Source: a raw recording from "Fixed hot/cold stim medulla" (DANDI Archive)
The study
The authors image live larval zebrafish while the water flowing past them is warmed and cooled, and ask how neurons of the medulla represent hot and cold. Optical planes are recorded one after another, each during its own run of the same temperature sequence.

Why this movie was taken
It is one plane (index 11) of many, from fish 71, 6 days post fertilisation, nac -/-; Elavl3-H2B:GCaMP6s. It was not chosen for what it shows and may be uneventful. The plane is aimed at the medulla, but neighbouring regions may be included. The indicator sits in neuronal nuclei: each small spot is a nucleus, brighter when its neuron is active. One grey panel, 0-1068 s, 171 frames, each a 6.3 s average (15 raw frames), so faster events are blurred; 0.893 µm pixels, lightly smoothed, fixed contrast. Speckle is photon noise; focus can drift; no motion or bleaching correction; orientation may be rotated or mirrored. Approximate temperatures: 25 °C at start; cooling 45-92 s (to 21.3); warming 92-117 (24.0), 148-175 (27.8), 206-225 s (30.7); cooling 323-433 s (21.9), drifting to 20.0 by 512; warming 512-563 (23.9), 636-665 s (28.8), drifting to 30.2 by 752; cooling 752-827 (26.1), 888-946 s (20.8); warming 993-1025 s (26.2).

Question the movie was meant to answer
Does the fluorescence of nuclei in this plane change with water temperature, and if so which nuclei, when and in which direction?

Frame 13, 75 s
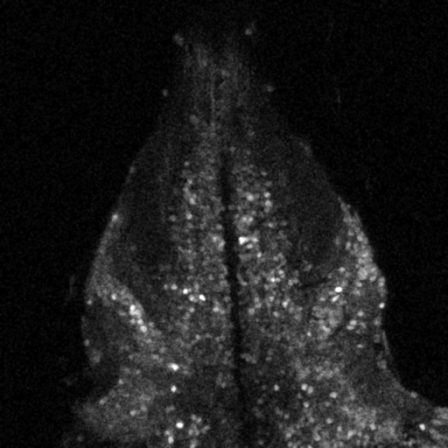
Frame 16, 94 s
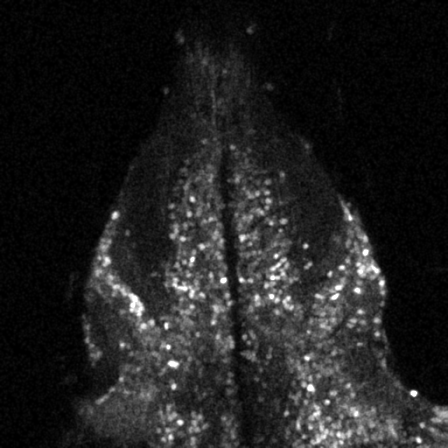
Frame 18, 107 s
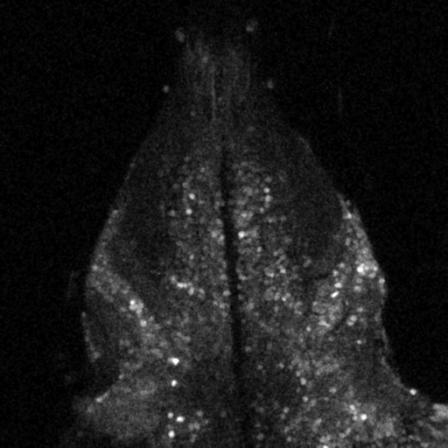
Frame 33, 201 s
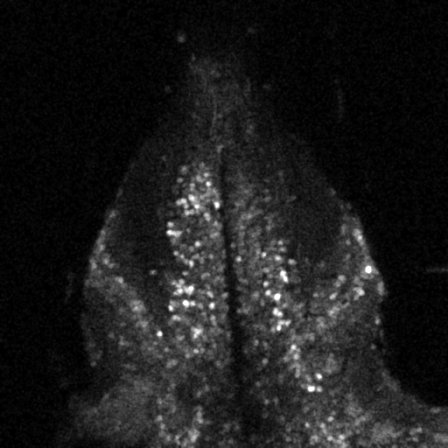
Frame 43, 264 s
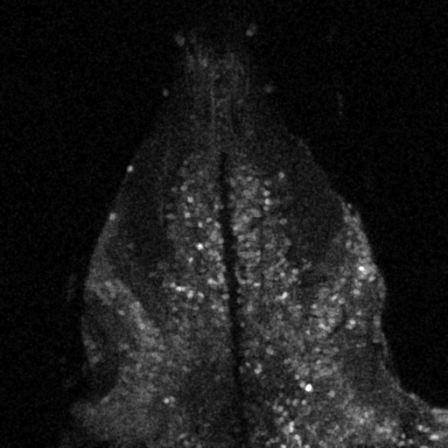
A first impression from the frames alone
Neighbouring neurons may cover different temperature ranges, one cool and one intermediate. Both nuclei are bright at 25 s (25 °C), near 364 s (cooling through about 27 °C) and at 785-880 s (about 28 to 25 °C). In colder water (484-515 and 911-974 s) the medial nucleus stays bright while its lateral partner is much dimmer. In heat (270-333 s) both are dim. The partner therefore looks like a cell tuned to intermediate temperatures, and the medial one like a cell active whenever water is cool. A shared focus change should affect adjacent nuclei similarly, so the split is informative. The partner also lights up in the cold surge at 452 s, so behavioural state can drive it too.

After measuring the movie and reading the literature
Neighbouring neurons differ, but not by temperature range
In one larval zebrafish, a hindbrain neuron beside the midline was bright whenever the water was cool. Its neighbour instead rose and fell with a scattered group of neurons, mostly while hot water slowly cooled, so it is not simply tuned to middle temperatures.

First, what could not be tested or came out against. There is no behaviour record, no red reference and only one optical plane, so any motor or thermal-history cause is untested. The population pattern described below is absent in two other fish (0 of 438 and 1 of 341 nuclei) and in a third plane of this fish (1 of 351).

Two nuclei beside the midline cleft do behave differently. In heat (264-327 s) both are dim. As the water cools towards 25 °C both brighten. In the coldest water the medial nucleus stays at the display ceiling while the lateral one falls to about half its peak. That much of the first reader's description holds.

The intermediate-temperature reading does not. Near 25 °C the lateral nucleus is bright for about one frame early on, dim at 628-641 s while its neighbour is bright, and near maximal at 867-879 s. It is bright in 19 of 23 frames at 24.5-28.5 °C while cooling from heat, in 1 of 9 otherwise, and in 8 of 48 colder frames. A temperature curve fitted on the first half predicts the second half for the medial nucleus (R2 0.67), not the lateral (0.05).

Other neurons predict it. Ten distant nuclei chosen on the first half explain 91-92% of its second-half variance. Being predictable is common here (median R2 0.56), but this cell is in the top 4%. Of 26 such followers, 24 return on the second cooling leg and none is active in two other periods near 25 °C; 10 are active in the second cold hold.

Could imaging make this? Tissue shifts by -5 to +6 px and the section flips between two states, so dimness in much of the warming is uninterpretable. Focus proxies explain 31% of the lateral trace and may scale it. But equal shifts give bright and dim epochs, and jumps occur with little structural change. Averaging 15 raw frames blurs bouts, so a long epoch could be a train of bursts. Fixed contrast clips peaks; excerpting is not involved, since all 171 frames were used. None of these would make neighbours diverge in step with distant cells.

No source paper was found. The nearest work opened, PMC12151342, concerns zebrafish neurons that mix temperature and behaviour; PMC9946826 shows intermingled thermal cells in mouse cortex. The result is a real dissociation wrongly labelled: one cool-following cell beside one ensemble or bout cell. Seen: traces, followers, focus controls. Inferred: their cause.

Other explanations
1. Static intermediate-temperature tuning (first reader), about 7%. For: bright on both passes through 28-25 °C. Against: 75-125 in most early and 618-645 s frames versus 185-246 at 861-886 s, all near 25 °C; bouts at 20-23 °C; held-out temperature R2 0.05.

2. Focus or thermal displacement alone, about 8%. For: local shifts span -5 to +6 px and track temperature change; the section flips; much of the sustained signal comes at -3 to -5 px; focus proxies explain 31% of L. Against: at 895-930 s shifts are also -3 to -4 px and match is 0.91-0.94, yet L is 97-115 apart from one bout; at 855-880 s shifts are only -1 to -2 px and L is bright; M stays bright as L jumps. Focus may still scale amplitude.

3. Spontaneous or motor-state ensemble with no thermal component, about 40% (overlaps the best explanation). For: bouts from 20 to 28 °C; 10 of 48 cold frames have the peers active. Against: 20 of 23 frames in the cooling-from-heat band have them active. Two legs in one movie cannot settle it.

4. Global surges. General activity index: rho 0.60 with L (0.66 fast part), 0.32 (p=0.07) in cold frames. A partial cause; L follows a specific ensemble better.

5. Optical bleed from M, <2%. At 917 s L goes 96 to 178 while M goes 247 to 245, though M is near its ceiling there; at 835-842 s L falls 244 to 114 with M 214 to 210, unsaturated mean.

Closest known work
PMC12151342 (opened; passages read) is the nearest: larval zebrafish. It describes earlier whole-brain imaging that found mixed-selectivity neurons integrating temperature and behaviour. Same: fish brain neurons that temperature alone does not explain. Different: it models those neurons over 25-28 °C and made no new recordings; no neighbouring pair or cooling-from-heat ensemble in the passages read. Left as new, if real: the ensemble's activity on cooling from heat and silence at the same 25 °C otherwise, in two planes of one fish.

PMC9946826 (opened; passages read): mouse insular cortex, intermingled cool, warm and broadly tuned cells; cool responses reflect size of change. Same kind: dissimilar neighbours, dependence on change. Different: mammal, short steps.

PMC8139836 (abstract only): a C. elegans interneuron encoding temperature and motor state.

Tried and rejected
- Generality of the ensemble: came out against in both other fish and in plane 1. Plane 2 and fish 88 also have poorer structural match on the legs (0.63-0.74), so their result is weaker evidence either way.
- Base rates for the leg-1 selection: nuclei active on leg 2 among all are 23% (main), 16% (plane 6), 20% (plane 2), 12% (plane 1), 16% (fish 72), 27% (fish 88). Among leg-1 picks 60/91, 17/29, 27/44, 13/28, 2/12, 13/35. Active beforehand 4/91, 1/29, 17/44, 7/28, 1/12, 10/35.
- Adjacency of L-like and M-like nuclei: 8 pairs versus 5.3 by shuffle, p=0.16; p=0.95, 1.0, 0.20 in three other movies. No spatial rule.
- Spectral embedding as a focus axis: second axis follows L at rho 0.88 but carries activity, so not used.
- Whole-frame registration misaligned the pair; local registration used.
- A check stopped on an empty window; rerun as a check.
- Correction to my first draft: shifts span -5 to +6 px, not 'up to 10'.

